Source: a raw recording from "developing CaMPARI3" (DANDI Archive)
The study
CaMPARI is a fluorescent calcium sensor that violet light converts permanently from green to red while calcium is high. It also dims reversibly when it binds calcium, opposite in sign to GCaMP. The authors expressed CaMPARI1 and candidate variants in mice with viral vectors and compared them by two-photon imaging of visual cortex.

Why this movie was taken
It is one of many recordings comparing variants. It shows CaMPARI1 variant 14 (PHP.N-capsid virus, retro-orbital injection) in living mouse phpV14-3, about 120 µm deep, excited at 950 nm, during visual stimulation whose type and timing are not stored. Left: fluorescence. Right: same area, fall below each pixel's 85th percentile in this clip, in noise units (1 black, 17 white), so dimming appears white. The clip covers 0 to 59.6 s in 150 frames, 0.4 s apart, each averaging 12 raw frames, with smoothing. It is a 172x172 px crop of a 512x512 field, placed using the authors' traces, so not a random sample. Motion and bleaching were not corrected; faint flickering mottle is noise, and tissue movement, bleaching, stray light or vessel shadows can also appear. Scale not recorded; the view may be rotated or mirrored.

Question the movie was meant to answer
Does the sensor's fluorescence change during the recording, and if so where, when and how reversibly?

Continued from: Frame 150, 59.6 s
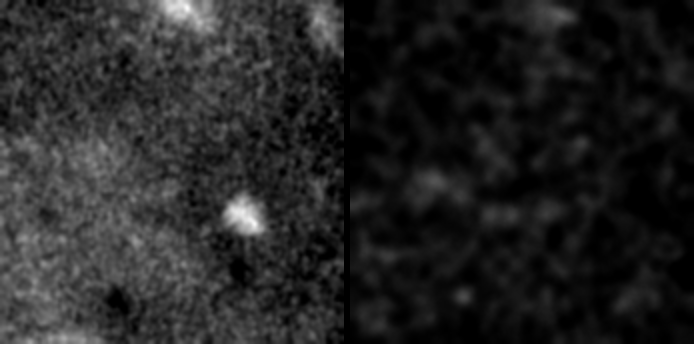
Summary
Neurons in superficial mouse visual cortex carry CaMPARI1 variant 14, which dims when its calmodulin binds calcium and should brighten as pumps clear the calcium. The tissue starts slightly dim and reaches its bright, low-calcium level within about two seconds. The neuropil then dims weakly and broadly near 8, 12, 17, 21 to 27, 32, 35, 39.6 and 57 s, strongly from 45 to 50 s, and again at 59.6 s. It recovers each time except the last, or passes straight into a further rise.

The upper cell dims with nearly all of these. Its lower lobe loses about 30% of its signal at 12.4, 18.8 and 32 s, 40% at 35.6 s, 55% at 24.4 s and 65% at 46.8 to 48 s, its deepest episode, which lasts from 45.2 to about 52 s. The compact cell stays near its bright level apart from a doubtful 13% dip near 24 s and a clear one that begins at 46.0 s, reaches nearly 30% at 48.0 s and fades slowly to about 55 s. The upper right cell also dims by about a third at 48 s. Repeated spiking in the upper cell, with shared input to the neuropil, fits this pattern.

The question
The movie answers this largely. Fluorescence does change: strongest in the upper cell, broadly in the neuropil, and once in every labelled cell. The changes start within about a second and reverse over about one to seven seconds, with the map almost black at 28.8, 42.4 and 53 to 55 s, so bleaching and permanent conversion do not explain them. Only the final dimming has no visible recovery.

Calcium is the likeliest cause. The compact cell moves by no more than about 3% of its width and keeps its shape, and most small bright processes keep their contrast while cell bodies and neuropil fade. A depth shift should do the opposite (PMC7318612), and a fall in illumination would dim everything by the same fraction and at the same speed. A small depth or blood-volume contribution is not excluded, and without stimulus times no change can be called a visual response.

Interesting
The upper cell usually recovers after the neuropil. In the largest episode the neuropil is half recovered at about 49.6 s, the upper lobe and compact cell at 50.4 s, and the rest of the upper cell at 51.2 s. Another recording from this mouse at a different depth shows the same kind of event, with one cell body outlasting its neuropil by more than a second. I am fairly sure of the delay but unsure of the cause. Cell bodies may clear calcium more slowly, or spiking may outlast synaptic input. Slow release by the sensor may add to it, since purified CaMPARI1 unbinds calcium at only about 0.3 per second (PMC6202339), but the neuropil carries the same sensor. Simultaneous electrical recording would separate these.

The two main cells differ: the upper one joins nearly every episode, the compact one clearly only the largest. They may differ in cell type, tuning, excitability or health, or the compact cell may hold so much sensor that small calcium loads barely show. My confidence is low. Known stimuli and cell-type markers would test this.

The broad dimming comes every few seconds before 25 s and irregularly later. It could follow the stimulus, arousal or running, or a spontaneous network rhythm. This is a guess. Recording stimulus times, running and pupil size alongside a calcium-insensitive second fluorophore would test it and exclude residual movement.

